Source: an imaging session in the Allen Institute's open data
# Inhibitory neurons in visual cortex echo each flash, but only while the mouse is still

A grating appears for a quarter of a second and vanishes. The inhibitory neurons of the primary visual cortex (V1) respond, then quieten. A third of a second after the screen has gone blank, most of them become active again, together, with nothing new to see.

In the mouse described here, this echo ran through four in five inhibitory cells in the upper 300 µm of cortex. It included cells that the grating excited and cells that it suppressed. It hardly mattered which grating had been shown. What mattered was the body: a slight movement of the running wheel removed most of the echo and left the main visual response standing. Taken together, the same cells also signalled nearly every change of grating, even during long stretches when the mouse ignored the task.

## The circuit and the experiment

Cortical inhibition comes from several families of neurons. Parvalbumin (PV) cells act quickly on the cell bodies of excitatory neurons, and somatostatin cells act on their dendrites. VIP cells mainly inhibit other inhibitory cells. Layer 1, just under the surface, has inhibitory cells of its own and essentially no PV cell bodies.

This female mouse, four and a half months old, made the fast calcium indicator jGCaMP8s in inhibitory neurons of all families. Two-photon imaging followed 598 cells for an hour, in eight planes 400 µm wide and 38 to 298 µm deep. The families were not marked separately, so any cell-type name below is an inference. Activity is given as ΔF/F, the percentage change in a cell's fluorescence.

The mouse was at an early stage of learning to report visual changes. A grating flashed for 250 ms every 750 ms, 4,804 times in all. Now and then it turned by a right angle, and a prompt lick earned water. The four gratings formed two pairs of like orientation, 0°/180° and 90°/270°.

The mouse worked for 25 minutes, stopped for about eight, worked for another eleven and then largely gave up. It caught 80 of 107 changes while working and 6 of 133 otherwise. It also guessed, licking at 30% of comparable unchanged flashes in its first spell and 8% in its second. It fidgeted often but ran for only 1.5% of the hour, so this is mostly a portrait of cortex in a sitting animal.

## One flash produces three beats

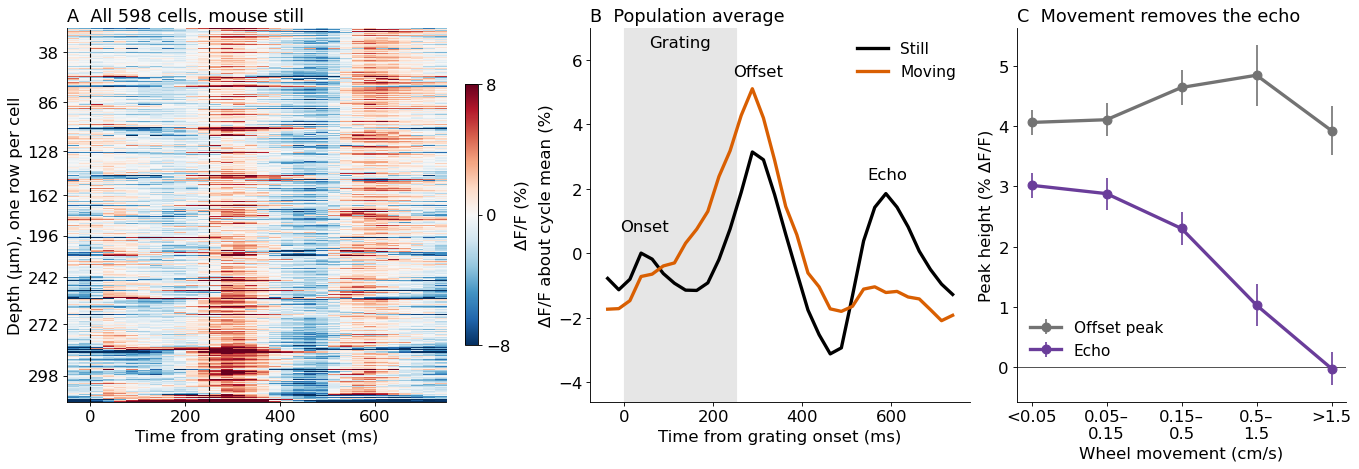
When the mouse was still, each repeated grating set off three peaks of activity (panels A and B). A small one came about 45 ms after the grating appeared. The largest came at about 295 ms, just after it disappeared. Activity then sank to a trough at 470 ms and rose to the echo at 580 ms. The intervals between these peaks are more certain than their absolute times.

The second beat, called the offset peak here, began to build while the grating was still on. It probably combines a delayed response to the grating with a response to its removal. Measured against the activity on either side, it averaged 4.1% ΔF/F. The echo averaged 3.1%, three quarters as much.

The echo was reliable in 79% of cells, and in none when the recordings were scrambled in time. It was similar for all four gratings, at 2.8–3.3%. From flash to flash it waxed and waned jointly in superficial and deeper cells (correlation 0.75), as did activity at other moments in the cycle. Some of any cell's signal is stray glow from the neuropil, the surrounding mesh of axons and dendrites. Even with all of that glow subtracted, 58% of cells kept their echo. It was common at every depth. It reached 95% of cells in layer 1, but that lead disappeared when the glow was subtracted equally in all planes.

The echo followed the offset peak by about 290 ms, one cycle of a 3.5 Hz rhythm. Other work has found that visual stimuli trigger oscillations of roughly 3–5 Hz in mouse V1, especially once they are familiar (Einstein and colleagues, 2017; Gao, Lim and Chubykin, 2021). Rhythms in this range have been tied to the loop between thalamus and cortex (Nestvogel and McCormick, 2022). A plausible mechanism is that the visual volley leaves thalamic cells inhibited, and that their rebound drives cortex a second time.

That mechanism is a guess. The next grating always arrived before a further cycle could, so the echo might be a single rebound. Because the flashes never broke rhythm, anticipation also remains possible. But the echo was already fading when the next grating came, and it continued while the mouse ignored the task.

## Movement removes the echo

When the wheel was moving, with no licking, the echo fell from 3.1% to 0.5% ΔF/F. The offset peak held its size, at 4.1% in stillness and 4.5% in movement. The loss was graded (panel C above). Wheel movement of 0.5–1.5 cm/s cut the echo to a third or less, and anything faster abolished it. Of the cells with an echo, 98% had a smaller one during movement. Shaking of the image is an unlikely cause, since it would hardly erase one peak and spare another 290 ms earlier.

Movement also lifted the cells' average level from 10% to 39% ΔF/F, a shift left out of panel B. The echo was not simply lost against a ceiling, because it vanished even in cells whose level did not rise.

The echo returned quickly. It was back at full strength, 3.7%, on still flashes only a second or so after a movement. Its gate therefore seems to follow movement, or the arousal that comes with it, from second to second.

There was also one lasting drop. The echo held at 4.0% for the first twenty minutes, then fell at about the time the mouse first stopped working. It was 2.8% in that pause, 2.7% when the mouse resumed work and 2.8% in the final pause. The offset peak was much the same in the first and last twenty minutes (4.1% and 4.4%). The drop was clear in the deepest plane, where the focus drifted least, and could reflect habituation or waning thirst. Thousands of repetitions within the hour thus did nothing to strengthen the echo, whatever familiarity may do over days.

Movement is known to depolarise thalamic neurons, which would prevent the deep inhibition that a rebound needs. This would explain why both the trough and the echo shrank. One difference counts against equating the echo with the familiarity oscillation: that rhythm is reported to weaken with movement but remain strong.

## Depth sorts the cells by how they greet the grating

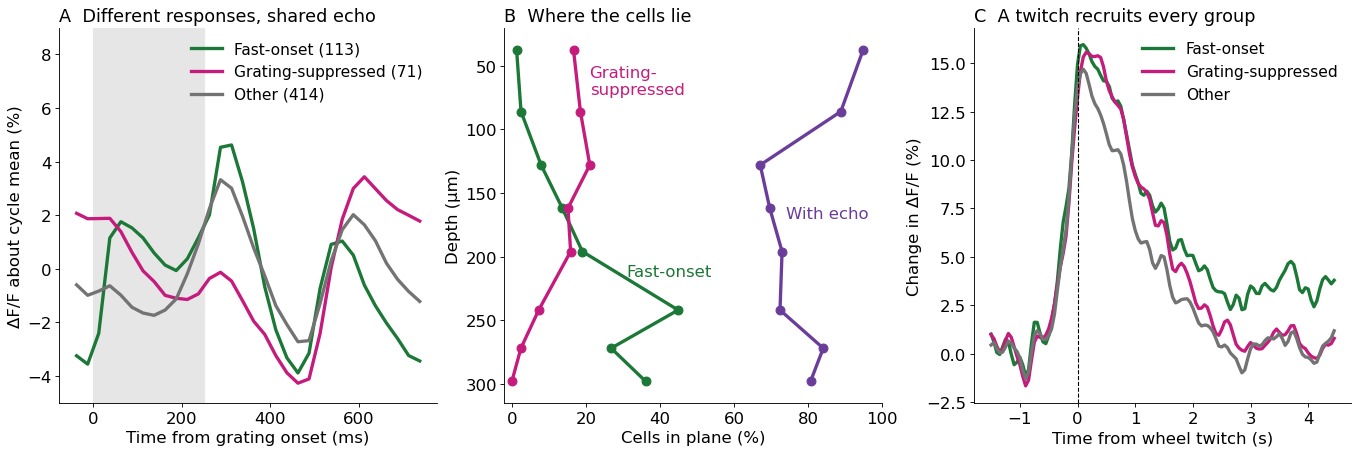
The first beat belonged to a minority. In 113 cells, 19% of the total, fluorescence jumped within 80 ms of grating onset, by 5% ΔF/F on average (panel A). These fast-onset cells made up 2% of the cells above 100 µm and 35% of those below 200 µm. At 242 µm they reached 45% (panel B). Their echo also peaked a few tens of milliseconds before that of the superficial cells. Their speed and their scarcity in layer 1 suggest PV cells driven by the first wave of input from layer 4 and the thalamus.

Another 71 cells, 12%, lost activity while the grating was on and regained it during the blank. Only part of this fall is suppression by the grating. The rest is the previous echo fading, for the fall was half as large when that echo was missing. These suppressed cells had the opposite distribution, making up 18% of cells above 200 µm and 3% below. VIP cells behave similarly in trained mice, being suppressed by familiar images and ramping up between them (Garrett and colleagues, 2020). If these are VIP cells, a related pattern is already present with simple gratings, early in training. In stillness their recovery came mostly as a step at the time of the echo, with no steady climb towards the next flash.

Both kinds of response held up on flashes not used to identify the cells. They are nonetheless the ends of a continuum, and most cells lay between, rising late in the flash. The echo cut across these differences, appearing in 76% of fast-onset cells and 83% of suppressed cells.

## A twitch outweighs the grating

The mouse sometimes nudged the wheel without licking and then settled again. In 35 such twitches the wheel travelled a median of 6 mm. Yet the population rose by 15% ΔF/F, more than three times the offset peak (panel C above). Activity increased in 79% of cells and decreased in fewer than 1%. It began just before the wheel moved and had largely subsided within three seconds. Bouts of unrewarded licking likewise recruited 91% of cells. The early start and uniform sign argue against cells simply being jolted in and out of focus.

Twitches recruited the groups about equally, but sustained walking separated them. It raised the suppressed cells by a median of 64% ΔF/F, the fast-onset cells by 24% and the rest by 32%. This comparison rests on less than a minute of walking. It agrees with evidence that locomotion activates VIP, somatostatin and PV cells alike during visual stimulation (Pakan and colleagues, 2016). Arousal signals such as acetylcholine, together with input from motor areas, are likely sources.

Even in stillness the cells fluctuated together, and distance barely mattered. Within a plane, flash-to-flash fluctuations correlated at 0.25 for cells less than 50 µm apart and 0.24 for cells more than 300 µm apart. Between well-separated depths the figure was about 0.20. Whatever drives these shared fluctuations acts on a patch of cortex wider than the one imaged.

## The cells report changes that the mouse ignores

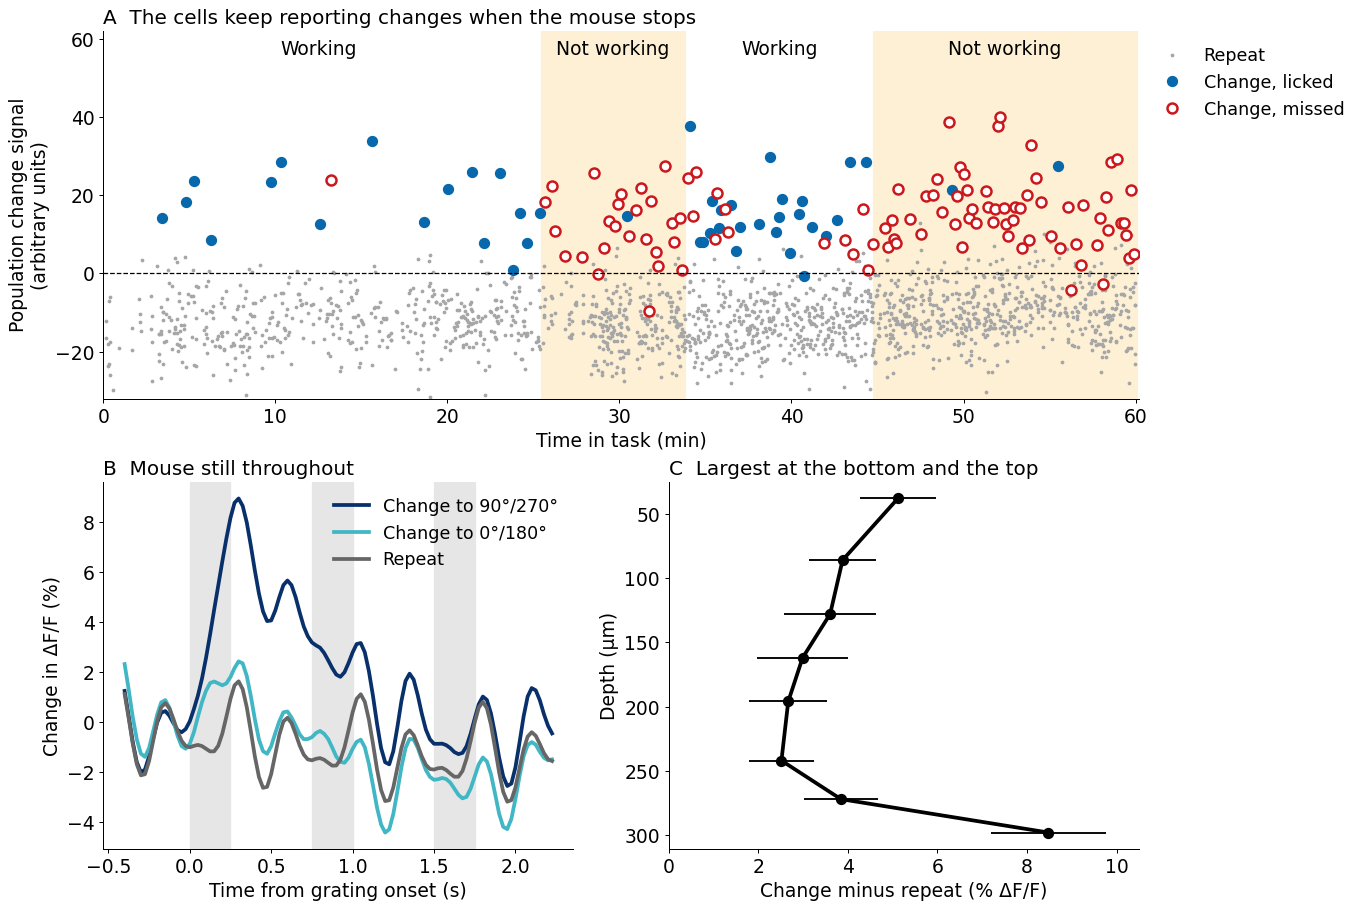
Because movement is so potent, the visual response to a change is best seen in the 143 changes during which the mouse stayed still for at least 400 ms. Between 100 and 300 ms after onset, a changed grating raised the population by 4.4% ΔF/F above its preceding level. A repeated grating raised it by 0.1% in the same window. Half of the cells (51%) responded reliably more to a change, and only three cells responded less. With all neuropil glow subtracted, 30% still responded more.

The signal survived the mouse's loss of interest (panel A). The pattern across cells could identify single changes it had not been fitted to, at a threshold crossed by 5% of repeats. While the mouse worked, the cells flagged 53 of 54 changes and the mouse licked for 41. While it was not working, the cells flagged 85 of 89 and the mouse licked for 3. The average response was 4.8% during work and 4.1% otherwise, a difference within the uncertainty, although a modest effect of engagement remains possible. The information was present in V1, so the failure to act very probably arose further on.

The extra response was brief. On average it had fallen by about nine tenths by the second flash of the new grating. It did not grow with the number of preceding repeats, over a range of 10 to 109. It was largest in the deepest plane, at 8.5% ΔF/F, and smallest at 242 µm, at 2.5%. It rose again to 5.1% in layer 1 (panel C).

Rapid adaptation is the simplest explanation. Repetition weakens the inputs tuned to one orientation, and a change recruits fresh ones. An inhibitory cell that pools both sets will respond to either switch. Indeed, cells that preferred the old orientation also rose, on average, when it was replaced. The deep maximum may reflect nearness to layer 4, and the layer 1 maximum may reflect feedback from other areas. Nothing here requires a dedicated signal of surprise.

## One direction of change is stronger

The task rewarded both directions of change equally, but this patch of cortex did not treat them equally (panel B above). A switch to the 90°/270° gratings raised activity by 5.7% ΔF/F, and a switch to 0°/180° by 2.8%. About four cells in five shared this bias. It was clearest when the mouse was not working, at 5.9% against 2.4%, so preparation to lick is an unlikely cause. During work the gap was at most about half as large, and less certain.

Behaviour leaned the same way. While working, the mouse caught 46 of 54 changes to the stronger orientation (85%) and 34 of 53 to the weaker (64%; p = 0.015). Inhibitory cells may be reflecting an orientation bias in the excitatory population around them, which makes one change more conspicuous. However, the changes that the working mouse caught evoked no reliably larger surge than those it missed. With only two orientations in one animal, the agreement could be coincidence.

## Inhibition is sensitive to where the stripes fall

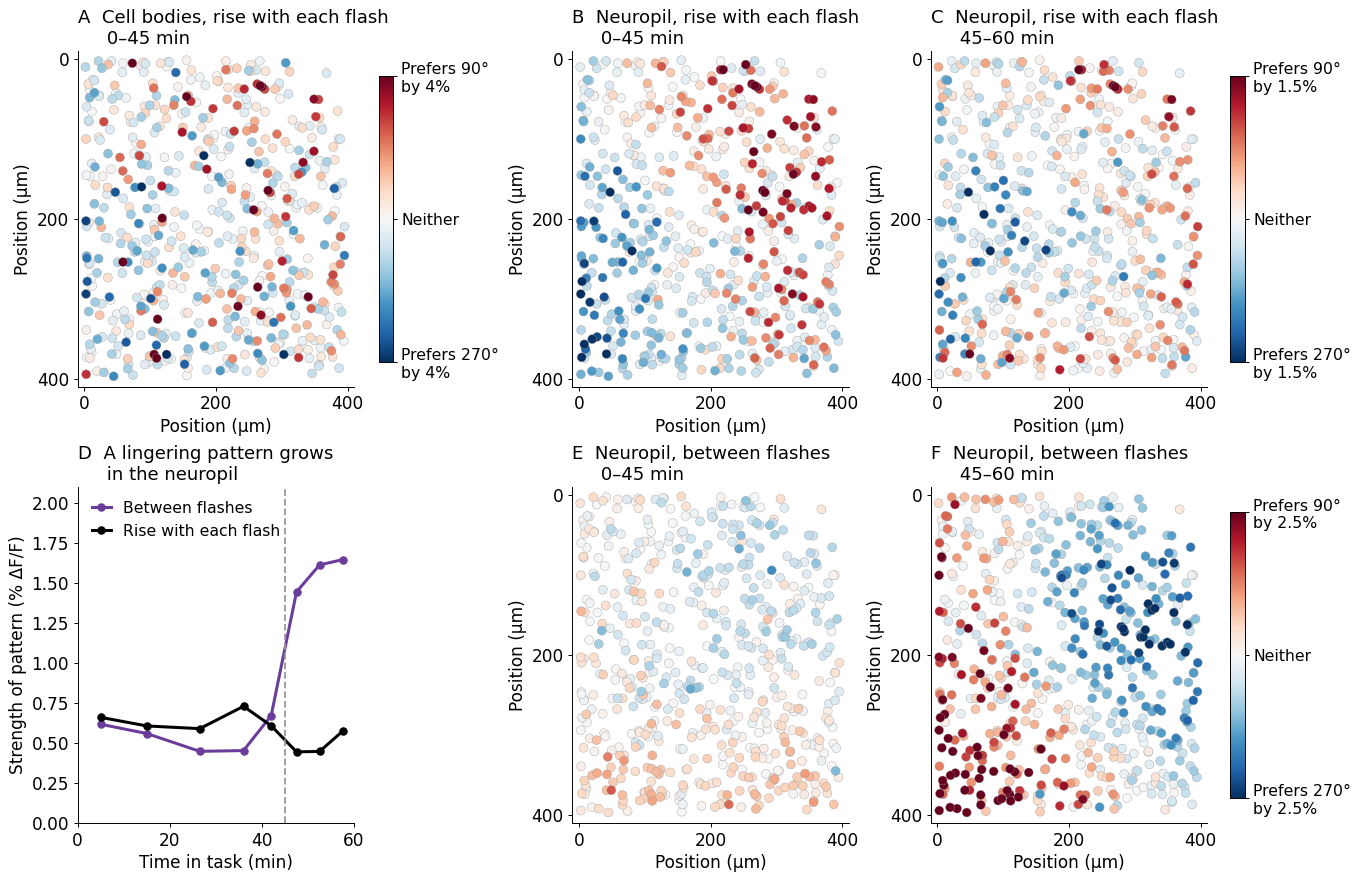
Inhibitory cells are often described as broadly tuned. Here 38% were more active during one orientation, rising from 27% in the top plane to 60% in the deepest. More surprisingly, 36% distinguished two gratings of the same orientation, against well under 1% by chance. Much of this preference lay in a level that carried over from flash to flash; counting only the rise with each flash, the fractions were 11% and 14%. From its activity during a single flash, the population told 90° from 270° with 99% accuracy, and 0° from 180° with 83%.

Turning a stationary grating through half a circle can alter only the placement of its light and dark stripes, so these cells are presumably sensitive to local brightness. Fifteen strongly selective fast-onset cells support this reading. The grating that drove them better on appearing (7.0% against 2.9% ΔF/F) drove them less on disappearing (2.3% against 6.1%). A cell that prefers darkening should do this, responding both to a dark stripe's arrival and to a light stripe's departure. The slow decay of calcium could account for part of the reversal.

In the maps above, all depths are overlaid and each dot marks a cell or the neuropil around it. Cell bodies with opposite preferences were intermingled (panel A). In the first 45 minutes, a cell's preference was barely related to that of cells within 60 µm of its position in other planes (correlation 0.08). The neuropil formed smooth patches that ran through the depths (0.58; panel B). Averaging over many fibres probably reveals the stripes projected onto V1's map of visual space, while each cell samples its own particular inputs. PV cells are known to connect most strongly with excitatory cells that share their selectivity (Znamenskiy and colleagues, 2024).

The neuropil also distinguished the two gratings while the screen was blank. At around 45 minutes this lingering pattern abruptly tripled in strength, from about 0.5% to 1.5% ΔF/F (panels D to F). It built up within a second of a new grating's first appearance and lasted through both flashes and gaps. The map evoked by each flash weakened somewhat but kept its broad layout (correlation 0.61 between the two periods; panel C). Individual cells partly kept their stripe preferences (0.43) and largely kept their orientation preferences (0.74). The pattern for 0° against 180° changed less.

The growth roughly coincided with the mouse's final withdrawal from the task, but nothing similar accompanied its first pause. The lingering pattern ran roughly opposite to the one evoked by each flash, as a negative afterimage of the stripes would. One guess is that a change in the eye, such as a wider pupil or steadier gaze, strengthened local adaptation to the stripes. No eye measurements were available to check. Whatever the cause, the inhibitory network carried a trace of the last grating through the half second in which there was nothing to see.

